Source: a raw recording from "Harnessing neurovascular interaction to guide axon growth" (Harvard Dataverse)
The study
The authors grow human brain endothelial cells (hCMEC/D3, unlabelled) and GFP-labelled human brain pericytes as microvessels in collagen/hyaluronan gels inside microfluidic devices. No neurons or axons are described in this assay.

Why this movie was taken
It is one of several stage positions in a barrier assay. 4-kDa FITC-dextran is perfused through the gel, outside the vessels; 10 U/mL thrombin, meant as a barrier-disrupting control, is mixed with it. Per the file name: low-hyaluronan gel, grown without flow, day 5, perfused at 1 µL/min. Cell and dye identities are inferred from the paper. Grey is 488 nm fluorescence from both GFP (bright cells) and dextran (diffuse), which share one channel; dye-excluding cells or lumens look dark. It is a single confocal plane at 0.82 µm/pixel, 61 frames, one per minute, 0 to 60 min. Time 0 is frame 1; perfusion onset is unrecorded. Contrast is fixed (gamma 0.7), with smoothing. The detector saturates in part of the field in some frames. Images are not registered, so gel or focus drift can shift cells or take them out of the plane. Not every field need contain a lumen.

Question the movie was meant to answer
How does fluorescence outside and inside any vessel lumens change over time during perfusion with dextran and thrombin?

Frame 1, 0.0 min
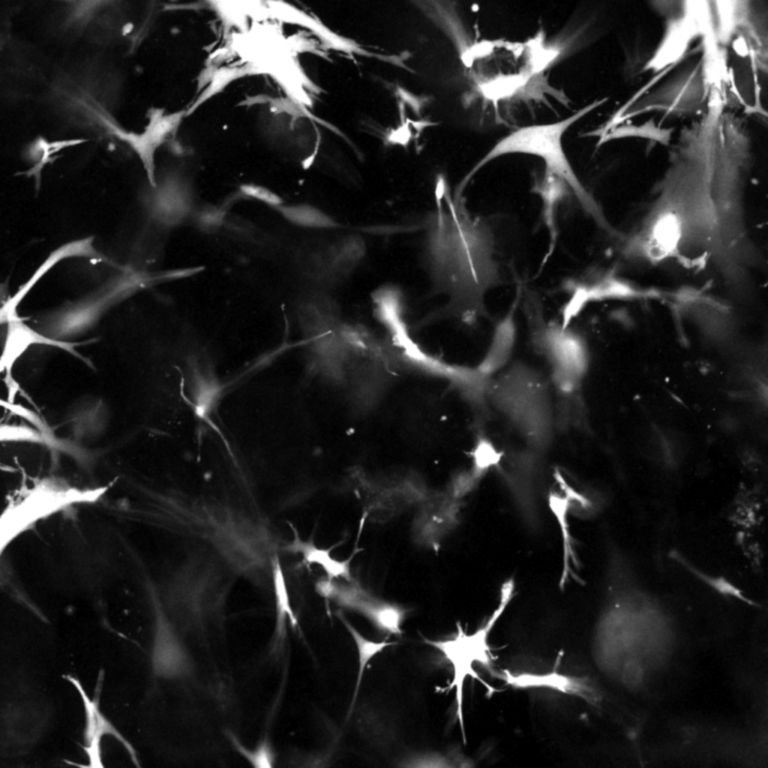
Human brain pericytes, spread through a soft collagen/hyaluronan gel, are the visible half of this tissue; the endothelial cells that should form the vessels carry no label. In brain capillaries, endothelial cells seal the wall with tight and adherens junctions, while pericytes hold the outside of the tube and support that seal. Here the test runs inward: 4-kDa dextran arrives in the gel, and an intact wall should keep the lumen darker than its surroundings. Thrombin, in other endothelia, activates PAR1 and drives RhoA-dependent actomyosin contraction that pulls junctions apart, so dye should then enter faster. Pericytes may respond to thrombin too.

At this moment the gel between cells is nearly black, so little dextran has probably reached this field, and the signal is mostly pericyte GFP. The pericytes are well spread and anchored, with stellate bodies, long tapering processes and fine spikes gripping the matrix; the softer glows are probably cells above or below the plane. Some arch around dark spaces, and one near the top forms a ring, as a cell wrapping a tube might. Without dye outside, however, a lumen, an endothelial cell and empty gel all look equally dark, so no vessel or barrier can yet be identified.

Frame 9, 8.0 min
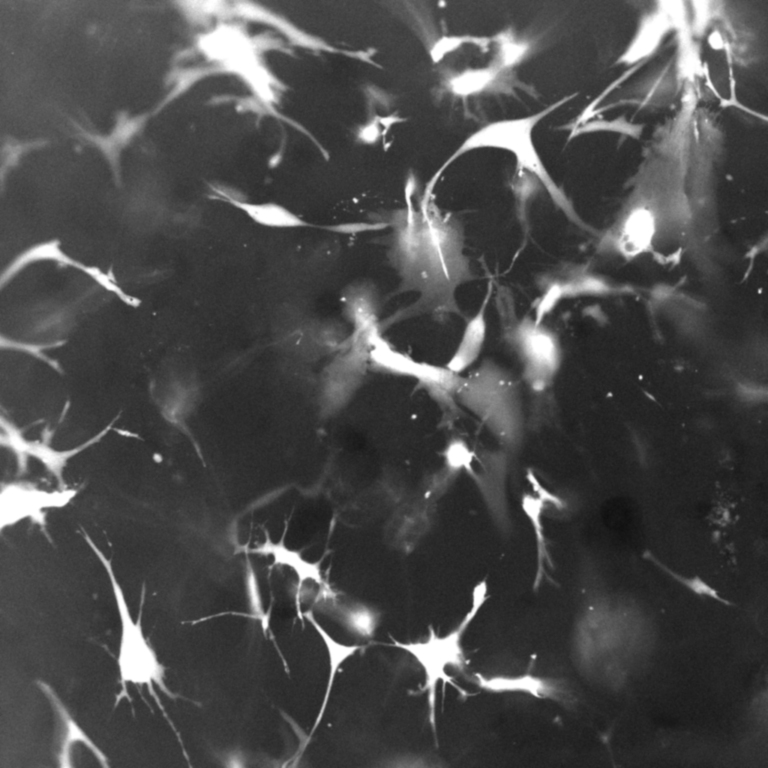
Dextran is now entering the matrix. The gel between pericytes starts to brighten within the first 1-2 min at upper left and by about 3 min at lower right, then climbs faster each minute to 8 min, most strongly toward the upper left. This suggests the dye is carried in from that side, with diffusion spreading it; 4-kDa dextran is small enough to pass freely through the mesh.

The space beneath the large arching pericyte fills to about the same grey as the open gel, so it is probably matrix rather than a sealed lumen. A soft, dark round patch emerges right of centre, below the midline, and may be an unlabelled endothelial cell or a lumen excluding dye; one plane cannot tell.

The pericytes shift together to the left by about 24 µm and some enter or leave focus, as if perfusion is deforming the gel. The newly sharp cell at lower left is therefore not newly spread. Pericytes that stay in focus keep their processes, so no contraction attributable to thrombin is evident.

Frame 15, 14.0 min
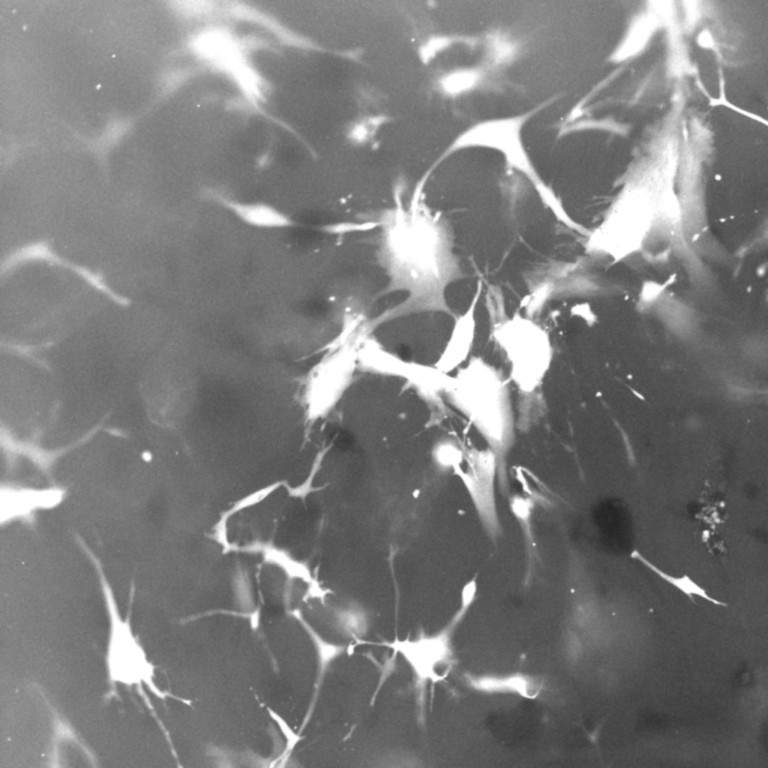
Dextran keeps accumulating in the matrix, and the gel between pericytes brightens at every minute from 8 to 14 min. The upper left stays ahead of the lower right, which supports delivery from that side, with dye still short of equilibrium across the field.

The dark patch right of centre now gives a stronger test: its surroundings brighten while it stays dark, so it excludes 4-kDa dextran at least over these minutes. Fainter dark patches appear near the bottom and below the central cluster. A lumen behind a tight wall would look this way, but so would an unlabelled endothelial cell body, so intact barrier function is not yet shown.

The central pericytes appear to swell and brighten, but those at upper left blur as the network slides further left. The gel is probably moving or tilting through the focal plane, bringing broad cell bodies into it. Such apparent rounding cannot be read as thrombin-driven contraction, and the arching pericyte keeps both long processes extended.

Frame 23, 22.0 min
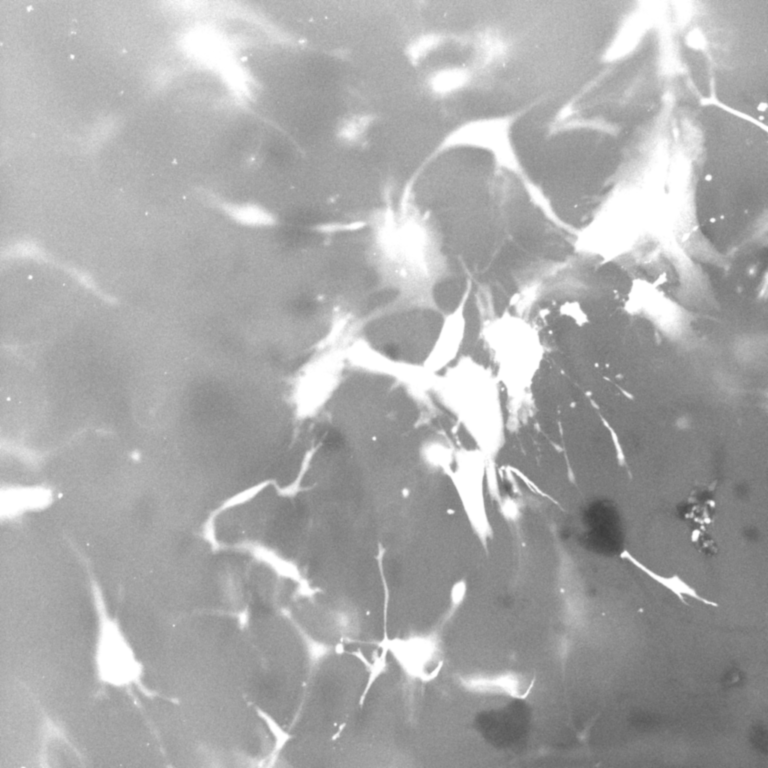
Dextran keeps loading the matrix. The gel brightens steadily from 14 to 22 min and stays brighter at upper left than lower right, so the dye has still not equilibrated. The pockets enclosed by the central pericytes brighten along with the nearby gel, so these cells form an open mesh around dye-accessible matrix rather than a seal.

The dark body right of centre lightens a little but remains much darker than its surroundings, and the one near the bottom now has a clearer outline. Both still restrict dextran. The slight rise inside could be slow entry, or haze from dye above and below the plane, so it is not evidence of a thrombin-induced leak. Their compact, rounded outlines could equally be unlabelled cells or cut lumens.

Pericytes at left blur while fine processes right of centre sharpen, consistent with continued gel or focus drift. The arching pericyte and its neighbours keep their attachments, with no clear retraction after this much exposure.

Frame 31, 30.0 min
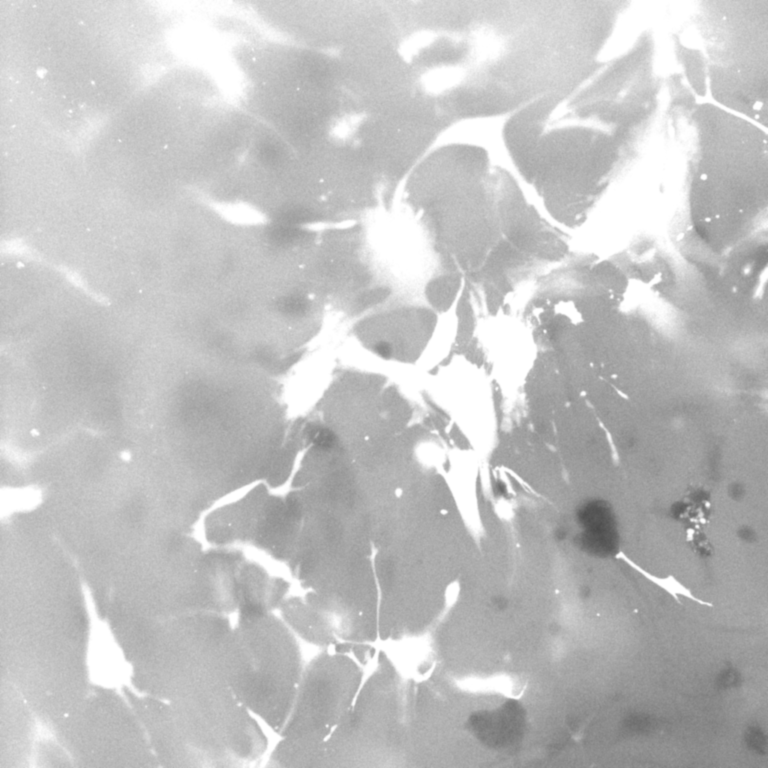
Dextran keeps loading the matrix, but more slowly: the gel brightens from 22 to 30 min at a rate that falls by about half, with the lower right still lagging. That rising background now reveals more dye-excluding bodies, including small round ones beside the granular cluster at right, near the central pericytes and at the lower right. Many are compact and isolated, which favours unlabelled cells, perhaps endothelial cells that did not join tubes, over a connected vessel network.

The large dark body right of centre stays strongly dark, holding about 40% of the nearby gel's brightness, now with a notched outline that could be two abutting cells. The steady proportion suits haze from dye above or below better than entry. The paler one near the bottom lightens slightly ahead of the gel around it, from about 62% to 69%, which a shift in depth could also produce. Neither shows a sudden thrombin-like leak.

The pericytes look fuller mainly because dextran adds to their GFP and saturates the detector. Their main processes persist, and the beaded strands beside the central cluster were already fragmented at 22 min. Pericytes at left slide slightly farther than those at right, suggesting gel strain rather than migration.

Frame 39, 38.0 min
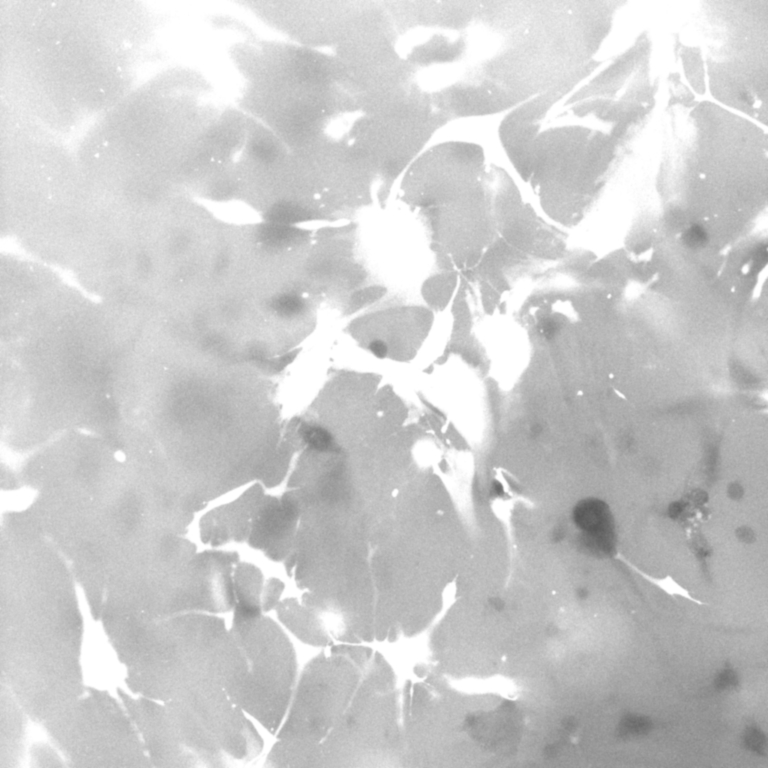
Dextran continues to fill the matrix, but more slowly: the gel brightens only slightly from 30 to 38 min, by similar amounts on both sides, so the lower right still lags.

The dye-excluding bodies now diverge. The one right of centre keeps about 40% of the gel's brightness but resolves into a round, ringed upper part and a paler lower part, which favours cells over one open lumen. The one near the bottom fades until its mottled interior reaches about 87% of the gel, while neighbouring dark bodies sharpen. Its outline stays traceable, as if dye were entering, but an overlapping field of the same gel, focused at another depth, already shows this body at over 90% of gel brightness by 15-27 min. The fading is therefore better explained by the plane moving to another level of the cell than by a failing membrane or wall. Dark streaks above and below the granular cluster probably belong to elongated unlabelled cells or thin sprouts.

The pericyte strands right of centre fade along their length rather than shortening, and the feathery lower edge of the adjacent pericyte dims in place. Both point to continued focal drift, not retraction; the arching pericyte stays anchored.

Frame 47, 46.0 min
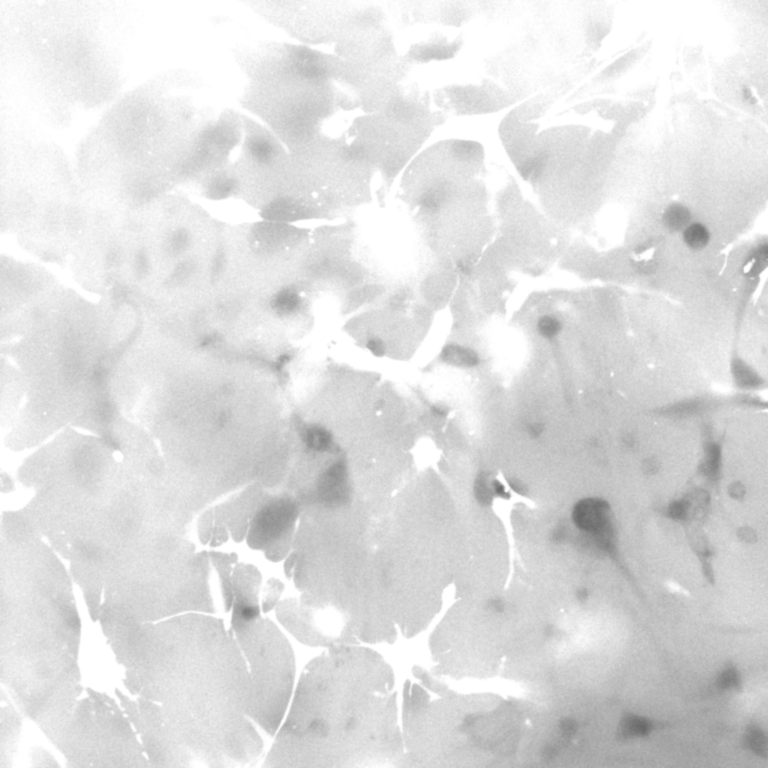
Dextran loading picks up again at about 40 min, so the apparent slowing was not a plateau. The overlapping and a neighbouring field brighten faster at the same minute, which points to a change in dye supply or illumination rather than in this tissue. The brightest gel along the upper edge begins to saturate.

The plane is swinging back: the U-shaped, forked and star-shaped pericytes regain nearly their starting forms, so many unlabelled cells now seen were probably there from the start, awaiting dye for contrast. The dark body right of centre, earlier a possible lumen, now shows a long tapering tail, and a smaller one near the central pericytes has a similar thin tail. Such polarity favours individual, probably endothelial, cells whose membranes still exclude dextran. A pair of smooth round bodies to the upper right also stays dark. Faint curved dark strands at left could be thin sprouts, but no continuous lumen can be followed.

Two small round bodies at far right sharpen into rimmed, mottled discs, their centres rising only from about 75% to 84% of the gel. The mottled one near the bottom reaches about 95%. Changing depth explains both better than dye entry.

The arching pericyte loses its lower right end as the neighbouring fan-shaped pericyte blurs and another process sharpens, which points to focal drift rather than thrombin-driven retraction.

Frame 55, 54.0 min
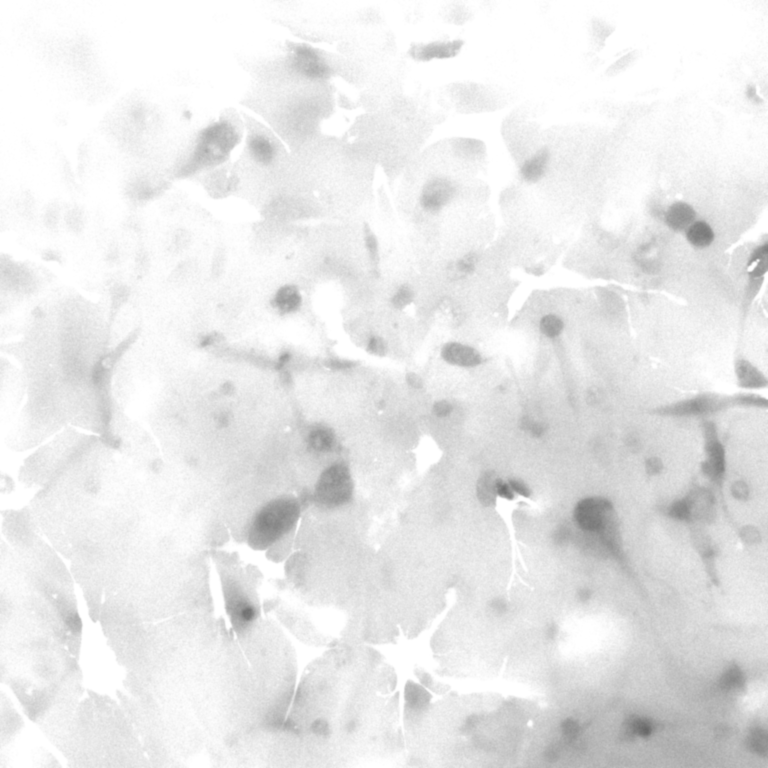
Dextran keeps loading the matrix, and the unlabelled cells still exclude it. The gel brightens from 46 to 54 min, so even the lower right is now pale, while the paired round bodies and the tailed cell right of centre stay dark.

Left of centre, two ovoid bodies sharpen and appear joined by a narrow neck. A mottled cell above them sends a thin strand to a branch point on a longer dark process passing beneath the central pericyte. These are probably endothelial cells linked by processes, perhaps an early sprout. The curved strand at left also resolves into a slender, branched shape. None shows a clear lumen, so wall permeability still can't be scored here.

This detail sharpens gradually over the whole interval, while pericyte processes in many parts of the field fade in place. Such field-wide, coordinated change fits a steady focal shift better than retraction. The arching pericyte's lost arms also reflect bright dextran erasing GFP contrast, so a thrombin response can't be judged from them.

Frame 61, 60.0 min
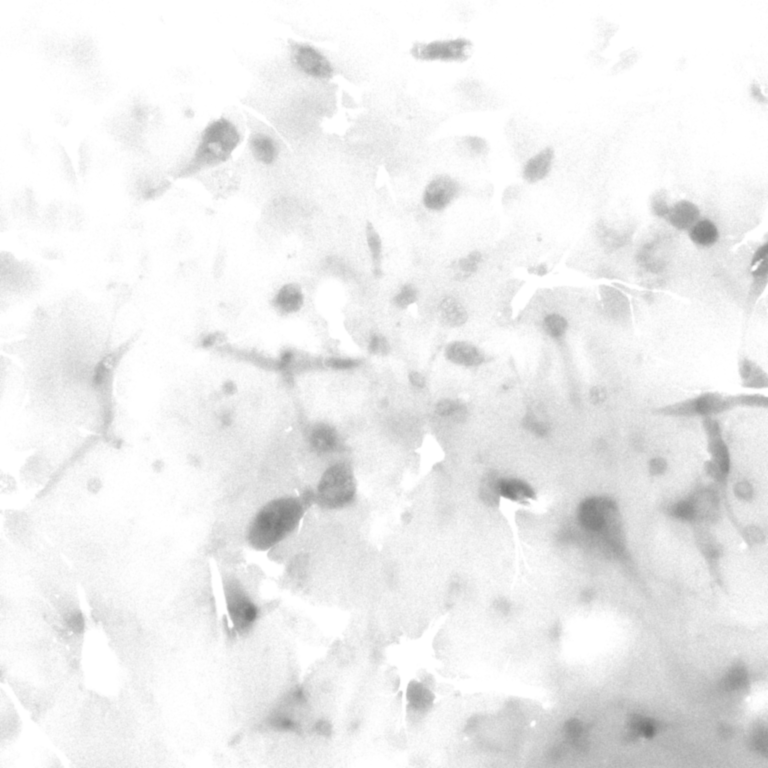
Dextran is still loading the matrix at one hour: the gel brightens slightly again, the lower right remains darkest, and saturation spreads across the upper and left regions. No steady state is visible.

Most unlabelled cells continue to exclude the dye. The joined ovoid bodies and the branched strand beneath the central pericyte stand out more clearly, and the slender cell at left shows a long process running toward the lower left. A third, paler round body, faint before, sharpens beside the pair at upper right. These are probably endothelial cells and short sprouts coming into focus, since they sharpen in place rather than grow. A honeycombed body near the centre has an interior close to gel brightness and may be vacuolated or degenerating. The small rings at far right hold about 83% of the gel's brightness, unchanged through the interval, so they show no ongoing dye entry.

The star-shaped pericyte's spikes fade into bright dextran and blur, so retraction can't be inferred. With no traceable lumen, this field can't show whether thrombin opened a vessel wall; it mainly records dye filling the gel around cells.

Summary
Human brain pericytes (GFP) and unlabelled, probably endothelial cells share a porous collagen/hyaluronan gel. The gel passes 4-kDa dextran freely, while intact cell membranes exclude it. At 0 min only pericytes show, because dye-excluding cells are invisible against dye-free matrix. Dextran arrives within about 2 min, fills the upper left first, loads fastest near 15 min, speeds up again near 40 min, and is still loading at 60 min with the lower right lagging. By 8-14 min, the first unlabelled cell stands out as a dark body right of centre; by 46-60 min many do, some with tails or branches.

The gel slides leftward by roughly 40-60 µm, mostly in the first 30 min, and the focal plane swings away and back. By 40-46 min the plane is close to the starting one, because the U-shaped, forked and star-shaped pericytes reappear with nearly their original forms. They show no gross retraction by then. Later losses of processes fit continued focal drift past that plane and saturating dextran.

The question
Only partly answered. Outside any vessel, fluorescence rises from about 1% of the displayed range (0 min) to 26% (14 min), 60% (30 min) and 77% (46 min); saturation, first along the upper edge and then across the upper and left regions, means the late rise is underestimated there. The faster rise at 40 min is shared by two other fields, so it reflects supply or illumination rather than local cells.

Inside vessels, it cannot be answered: no continuous lumen can be traced. The dark body right of centre, the best early candidate, looks like a tailed cell by 46 min. Its interior holds about 40% of gel brightness until 40 min and 50% at 60 min; an overlapping field at another depth shows it at 52-56% throughout, so haze and depth explain the rise. An untreated static field from another experiment also fills around persistently dark bodies, but it is not a matched control. With no scorable wall and unknown perfusion onset, neither thrombin-induced leak nor an intact barrier can be claimed.

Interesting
1. One cell seems to fill with dye, but probably does not. The mottled body near the bottom rises from about 62% of gel brightness (22-26 min) to 95% (46 min) while neighbours stay dark, as if its membrane failed. The overlapping field at another depth already shows it at 92-96% by 15-27 min, beside a cell at 55%, so depth is the likelier cause. Confidence is moderate to high. Propidium iodide with z-stacks, with and without thrombin, would test it.

2. Some unlabelled cells have honeycombed or mottled interiors at 60 min. These could be vacuoles, which in other 3D endothelial cultures can fuse into lumens (PMC5598984), or signs of degeneration. Confidence is low. A differently coloured fluid-phase tracer, a viability dye and longer imaging would separate these.

3. Several dark cells lie against pericytes, notably beside the forked pericyte (46 and 60 min) and the slender one at lower left (60 min). The overlapping field shows both pairs by 15-19 min, so they are not new contacts. This could be early pericyte-endothelial pairing before tubes form. Apposition in this plane is moderately certain, true contact less so. CD31 and N-cadherin staining in z-stacks, compared with randomised cell positions, would test it.

